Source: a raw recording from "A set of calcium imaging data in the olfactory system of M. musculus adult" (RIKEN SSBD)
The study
Two-photon calcium imaging of the adult mouse olfactory system, from sensory neurons to their axon terminals in glomeruli and mitral/tufted (M/T) cells. The experiments compare activity during nasal airflow and during odors at several dilutions.

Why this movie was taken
It is one of a series of short scans of the dorsal olfactory bulb in an anesthetized mouse, recording ongoing activity with no odor listed. The file name suggests Figure 2D; its exact role there is unknown. GCaMP3 (brighter when calcium rises) reports M/T cell dendrites in glomeruli; individual glomeruli are not labeled. Both panels show the same 509 x 56 µm strip, 0.66 µm per pixel. Top: gray fluorescence, lightly smoothed. Bottom: dF/F against the whole-movie mean, 5 µm blur: black no change, red/yellow/white increases (+12, +32, +60% or more), blue/cyan decreases (-10, -20%). Blue therefore means below the movie's own average, not necessarily inhibition. Detector offset is not subtracted, and motion and bleaching are not corrected. 120 frames, 0.061 s apart, 0.0 to 7.3 s. Breathing or sniff times and airflow condition are unknown. The recording was not chosen for what it shows and may be uneventful.

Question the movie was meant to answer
Without a listed odor, does the calcium signal of M/T cell dendrites change over several seconds, and if so, where and with what timing?

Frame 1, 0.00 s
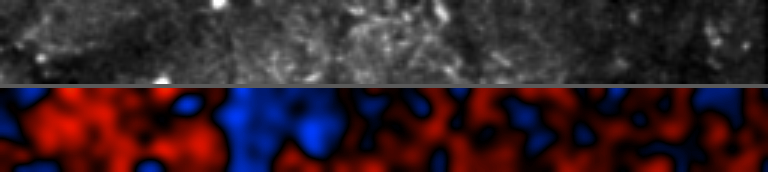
Mitral and tufted (M/T) cells, the output neurons of the olfactory bulb, are seen here through the apical dendrites they send into glomeruli. Each glomerulus is a neuropil ball, typically 50-100 µm across in mice, where axons of sensory neurons sharing one odorant receptor release glutamate onto the tufts, while periglomerular and short-axon cells shape the response. Calcium enters the dendrites through voltage-gated channels and NMDA receptors, and GCaMP3 reports it with a lag: the purified protein releases calcium with a half-time near 130 ms at 37 °C, and signals in cells decay more slowly (PMC4630588), so single spikes blur together. Even without odor, M/T cells fire spontaneously, and nasal airflow can drive them through mechanically sensitive sensory neurons. The recording asks whether such ongoing activity appears, and whether neighboring glomeruli share it.

The strip could span several glomeruli: fine, mottled dendritic neuropil is brighter in some stretches and separated by dimmer tissue. At this instant calcium is not uniform. A zone roughly 130 µm long sits modestly above its own movie average, while the adjoining zone, about 80 µm long, sits below its own. The rest is a fine patchwork near the mean, probably mostly noise. The sharp boundary suggests that separate glomeruli are in different phases of activity, but one frame cannot distinguish a decaying transient from slow drift, or a quiet baseline from inhibition.

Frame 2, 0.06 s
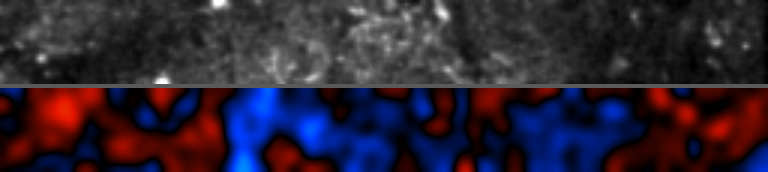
The M/T dendrites keep the same broad pattern: one stretch stays above its own mean and its neighbour stays below, with the boundary between them unmoved. Because that border survives a second frame, single-frame noise is a poor explanation. Separate glomeruli in different states remain likely, although tissue shift or slow drift could also hold such a pattern.

The elevated stretch has become patchier, while the low stretch is slightly lower. Weak below-average signal now also covers parts of the bright neuropil beyond it and a zone roughly 85 µm long farther along. GCaMP3 could lose only a modest part of a transient in 61 ms, so a slight shared fall would fit calcium being cleared after earlier activity. However, these changes are small, and the fine patches rearrange faster than the indicator should follow, so they are probably mostly photon noise or motion. No dendritic calcium transient has clearly begun.

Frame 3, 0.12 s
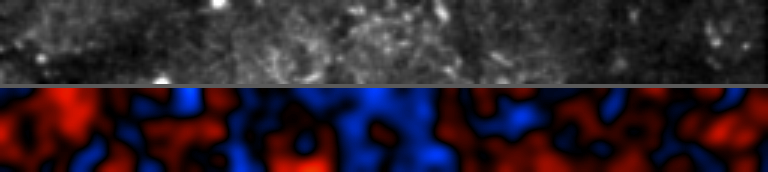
The M/T dendrites still show no clear calcium transient, and the contrast between the two neighbouring zones has weakened. Dendrites in the low stretch have mostly come back close to their movie average, with a weakly raised patch at one edge, while the bright neuropil next to it remains slightly low. The farther low zone has also broken into mixed patches. This reversal within 61 ms weakens my earlier suggestion of a shared fall as calcium was cleared, because a decaying GCaMP3 signal should have kept falling.

New calcium entry could lift GCaMP3 this quickly, for instance if a few tufts fired together, but the rise is no larger than the flicker between the previous frames. Photon noise or slight tissue movement is at least as likely. The outer part of the raised stretch has stayed above its mean for three frames, so slow activity or drift remains more plausible there than noise alone.

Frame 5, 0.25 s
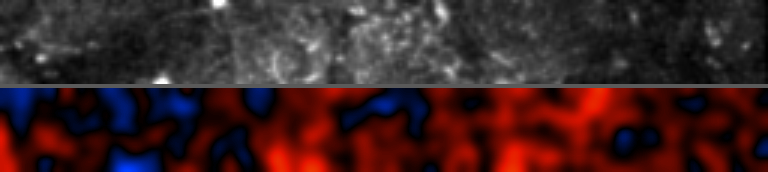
The M/T dendrites in the central and farther neuropil may be starting a weak, shared calcium rise. The farther zone, low or mixed in earlier frames, goes mostly above its movie average by 0.18 s over roughly 100 µm and stays there at 0.25 s. The coarse bright neuropil beside it is still low at 0.18 s, then turns mostly slightly positive. The neuropil on its other side also rises more evenly. A rise that holds and broadens over two frames fits GCaMP3 better than the earlier flicker did.

If real, this probably reflects tufts in several glomeruli receiving shared input, perhaps from airflow or spontaneous firing; the apparent stagger is only one frame. Most increases are about 12% or less, so tissue shifting in depth remains possible. A global brightness change fits poorly, because the outer stretch loses its elevation and becomes mixed. That loss weakens my suggestion of slow activity there.

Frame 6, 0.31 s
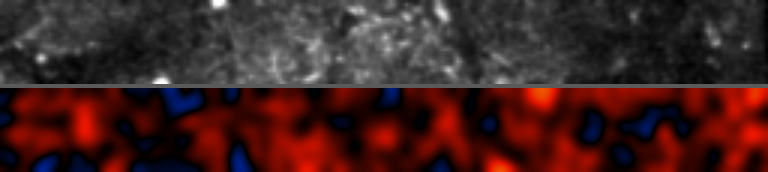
The M/T dendrites hold the weak calcium elevation for a third frame, but it is spreading out rather than growing. Dendrites in the central bright neuropil lose most of their remaining below-average patch, and the outer stretch, mixed at 0.25 s, turns mostly slightly positive, as does the far end of the strip. The farther zone, where the rise began, stays largely above its mean but is weaker and broken by small low patches; its one stronger spot, about 15-20 µm across, is new in this frame and could be noise.

Persistence still fits GCaMP3's slow decay, and near-simultaneous activity across glomeruli could come from shared airflow-driven input or linked spontaneous firing. However, a rise this widespread and shallow could equally reflect a slight focus shift or, because early frames are the least bleached, drift. My earlier argument against a global brightness change is therefore weaker, since the outer stretch has now joined in.

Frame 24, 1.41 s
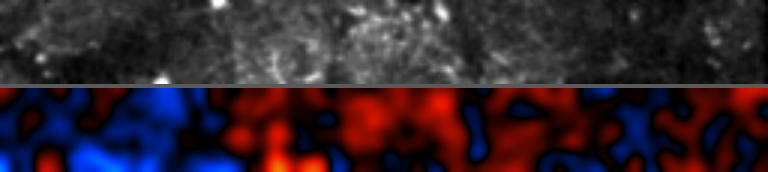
M/T tufts in the 70 µm block, the neighbouring bright neuropil and the farther neuropil now rise and fall together about every 0.3-0.35 s. The bright and farther neuropil dip at 0.43 s; nearly the whole strip rises at 0.55-0.67 s. The sharp-edged block, a plausible single glomerulus, then averages about +16 to +19% at 0.86-0.92 s and about as much at 1.23-1.29 s, with bright neuropil following one frame later the second time. Inhalation could pace this glutamate drive: anesthetized rodents breathe at 2-4 Hz, and sensory and M/T neurons lock to that rhythm even without odor (PMC7378796).

A second, slower signal sits inside the block. A branched process and a curved neighbour finish brightening by about 0.5 s and remain raised through every trough, with local peaks above +32%. Lasting calcium in a few tufts is likely, though local movement could mimic it. By 1.41 s the block average has fallen from +18 to +8% in about 120 ms. GCaMP3 could clear that much at body temperature, so this fall alone need not mean movement. The outer stretch is slightly below its mean, which again argues against a global brightness change.

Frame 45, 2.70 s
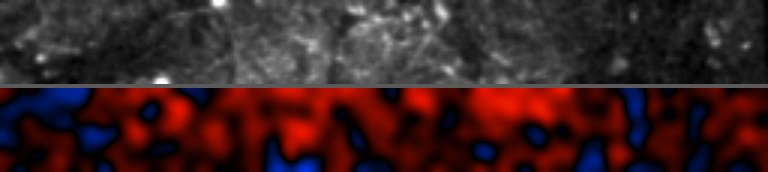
M/T tufts in the 70 µm block repeat their shared rise twice more and then drop to a lower level, while the rhythm continues beneath. The block averages +17 to +18% at 1.60-1.66 s and again at 1.90-1.96 s, with bright and farther neuropil rising less. The outer stretch next to the block rises just after, near +12% at 2.03 s, and tissue farther out by 2.09-2.15 s, as the three central zones fall below average. Bright neuropil briefly recovers at 2.33-2.39 s. The block is lowest at 2.45-2.52 s, the outer stretch rises first at 2.58 s, and a shallow shared elevation follows at 2.70 s, about +6%.

Opposite signs across the block's edge at 2.09 and 2.58 s rule out a purely global brightness change and suit glomeruli in different phases, perhaps paced by airflow.

The branched process and its curved neighbour fade smoothly from about 1.7 s, to half their earlier contrast by 2.15 s and a quarter by 2.70 s, without following each cycle. Calcium slowly falling in a few dendrites fits this, although local tissue movement is not excluded. Their fading also makes the whole block read lower against its movie average.

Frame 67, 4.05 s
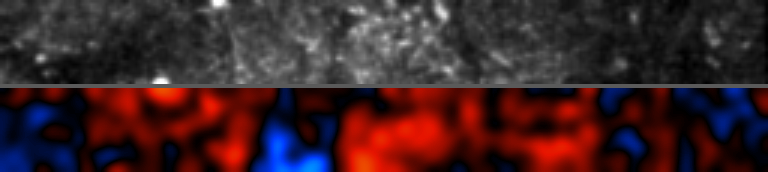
M/T dendrites continue the roughly 0.35 s rhythm, but neighbouring zones join its cycles unequally. Block and farther neuropil recover near 3.01 s while the bright neuropil is still low, about -9%. The shared rise at 3.31-3.38 s then lifts bright neuropil to about +14%, with farther neuropil and the less affected part of the block near +10%. A weaker cycle follows at 3.68-3.74 s, and most tufts are low again by 3.86-3.93 s. The outer stretch rises first at 3.99 s; bright neuropil reaches about +12% at 4.05 s, and farther neuropil +8%.

The outer stretch also led the recovery near 2.58 s, so some glomeruli may be driven at different phases of airflow; breathing movement could repeat such an order too.

The block's deepest patches lie where the branched process and its curved neighbour used to be bright. Those processes now keep only about a fifth of their earlier contrast, so the patches stay low even when the tissue around them rises. That low need not be inhibition: the earlier bright episode raised the average against which quiet dendrites are read. The fast rhythm and the slow loss of signal in a few processes therefore appear to be separate changes.

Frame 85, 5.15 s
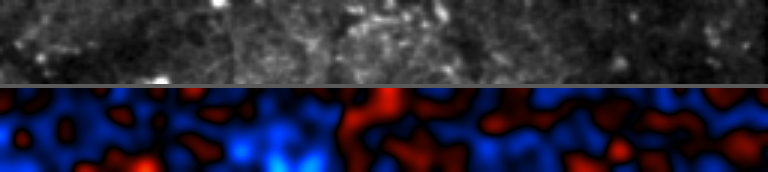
M/T dendrites in the bright neuropil hold their raised calcium state for about 0.1 s, peaking near +16% at 4.11 s, before tapering through a smaller rise at 4.36-4.42 s. The adjoining block does the opposite, falling to about -10 to -13% at 4.18-4.24 s. This opposition across a sharp border is strong evidence against global brightness change and suits glomeruli with different ongoing activity.

A low then spreads over the central zones, deepest in the block at 4.54-4.61 s, about -15 to -18%. The block recovers to just above average by 4.73-4.79 s while bright neuropil is still near -10%, and all central zones are low at 4.91 s. Most return near average together at 5.03 s, so the outer stretch's lead in two earlier recoveries is not repeated, weakening the idea of a fixed order.

By 5.15 s the block is about -8% again, while the bright neuropil keeps a weak, patchy elevation. A fall of that size in 120 ms is within reach of GCaMP3 clearing calcium, so its speed does not by itself implicate movement. The block's deepest patch stays low in most frames, as expected if the once-bright processes remain quiet.

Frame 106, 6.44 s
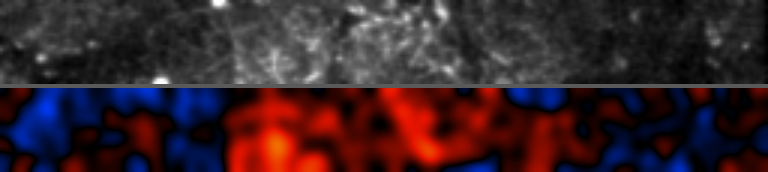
M/T dendrites in the 70 µm block climb out of their low state, carrying the roughly 0.35 s rhythm upward with them. The block averages about -15% at 5.22-5.28 s, touches its mean at 5.40-5.46 s, and is low again near 5.65 and 5.90-5.96 s. It then rises to +11% at 6.13 s, dips at 6.26-6.32 s and reaches +14% at 6.44 s. At 5.77-5.83 s bright neuropil is raised while most of the block stays low, so the zones differ in level even with a shared beat. Breathing at 2-4 Hz in anesthetized rodents (PMC7378796) could set that beat, either through airflow-driven input or through movement.

The branched process and its curved neighbour return gradually from about 5.7 s and keep gaining contrast through the 6.26-6.32 s dip; by 6.44 s the branched process lies under the strongest spot. A slow change insensitive to the fast beat suits renewed, lasting calcium in a few dendrites, although slow local movement is not excluded. The block's edge is sharp at 6.44 s, with adjoining outer tissue mostly low, against a purely global brightness change. Bright neuropil is already near +9% at 6.38 s, one frame before most of the block fills.

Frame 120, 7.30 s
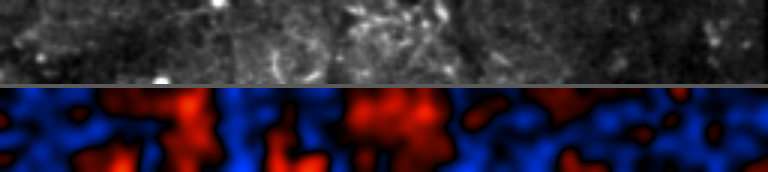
M/T dendrites in the block stay raised from 6.44 to 6.94 s and produce their strongest whole-block elevation so far, about +19 to +22% at 6.81-6.87 s. Bright and farther neuropil join that peak, near +15 and +10%, but at 6.69 s they had fallen to about -7 to -9% while the block stayed positive. Neighbouring glomeruli therefore share the roughly 0.35 s beat without sharing the slower level.

A shared low at 7.05 s spares only the two bright processes in the block. Tufts in the block and the adjoining outer stretch rise at 7.12 s while bright neuropil remains near -11%, with a sharp border between them. Farther neuropil joins at 7.18 s; bright neuropil becomes positive at 7.25-7.30 s, as most of the block falls back. Bright neuropil led the block near 6.4 s, so the order varies.

The block's fall from +13 to about -1% in 120 ms is compatible with GCaMP3 clearing calcium at body temperature, and opposite signs across borders favour local activity, perhaps airflow-driven. The branched process and curved neighbour stay bright through low and recovery, which fits dendrites with lasting calcium. Without a breathing trace, shared drive and some tissue movement cannot be fully separated.

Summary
Mitral and tufted (M/T) cells extend apical tufts into glomeruli, where sensory axons excite them and local interneurons shape the response. Calcium entering active dendrites brightens GCaMP3. Without a listed odor, the signal changed throughout, with zone averages mostly within about 20% of their mean.

Two time scales stand out. The 70 µm block and the farther neuropil, with the bright neuropil between them less regularly, rise and fall about every 0.35 s, near 2.9 per second, throughout the movie. Slower changes in level ride on this rhythm. The block is high at 0.86-1.96 s, with averages of +16 to +19% at several peaks, low through most of 2.2-6.0 s, and high again at 6.44-6.94 s, with its strongest average, about +22%, at 6.81 s. Bright neuropil has its own raised periods, especially 3.38 and 4.05-4.18 s.

Within the block, a branched process and a curved neighbour are bright at about 0.5-1.7 s, fade over the next second, and return from about 5.7 s.

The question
Yes, the calcium signal changes within seconds, most clearly in the block, bright neuropil and farther neuropil. The outer stretch follows the fast rhythm only weakly, and the far end barely does. Opposite signs across borders, such as block low and bright neuropil high at 4.18 s, exclude a purely global brightness change. The central zones keep nearly the same average phase of the fast rhythm, within about 20 ms; individual recoveries can be staggered by a frame or more and their order varies. How much is neural is not settled. GCaMP3 clears calcium with a half-time near 130 ms at body temperature (PMC4630588), so rapid falls alone do not imply movement. The same fine dendritic structure brightens between lows and highs without a detectable change of focus, which favours calcium, but breathing was not recorded.

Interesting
1. The block and outer stretch differ sharply at a fixed, nearly straight border, where the fast rhythm weakens about fourfold. It could separate glomeruli receiving different receptor inputs. A scan seam is unlikely, because two companion strips show borders at other positions. I am fairly confident the border is anatomical, less so that it is glomerular; a labelled glomerular map would test this.

2. The branched process and its curved neighbour change together and slowly, while the rest of the block and the neighbouring zones keep their fine structure. They may belong to one tuft with lasting calcium. A thin process in the outer stretch does not share their time course, so a strip-wide focus shift is a poor explanation; local movement remains possible. A calcium-insensitive red label and fast volume imaging would separate these.

3. The 0.35 s rhythm lies in the 2-4 Hz range reported for breathing in anesthetized rodents, and sensory and M/T neurons lock to breathing without odor (PMC7378796, PMC5179112). Two companion strips show a similar rhythm, near 2.7-2.9 per second, strongest in particular glomerulus-like zones. Breathing is therefore a likely pacemaker; network or arousal state might set the slower level. Recording respiration, then blocking the nostril or controlling airflow by tracheotomy, would separate sensory drive from movement.

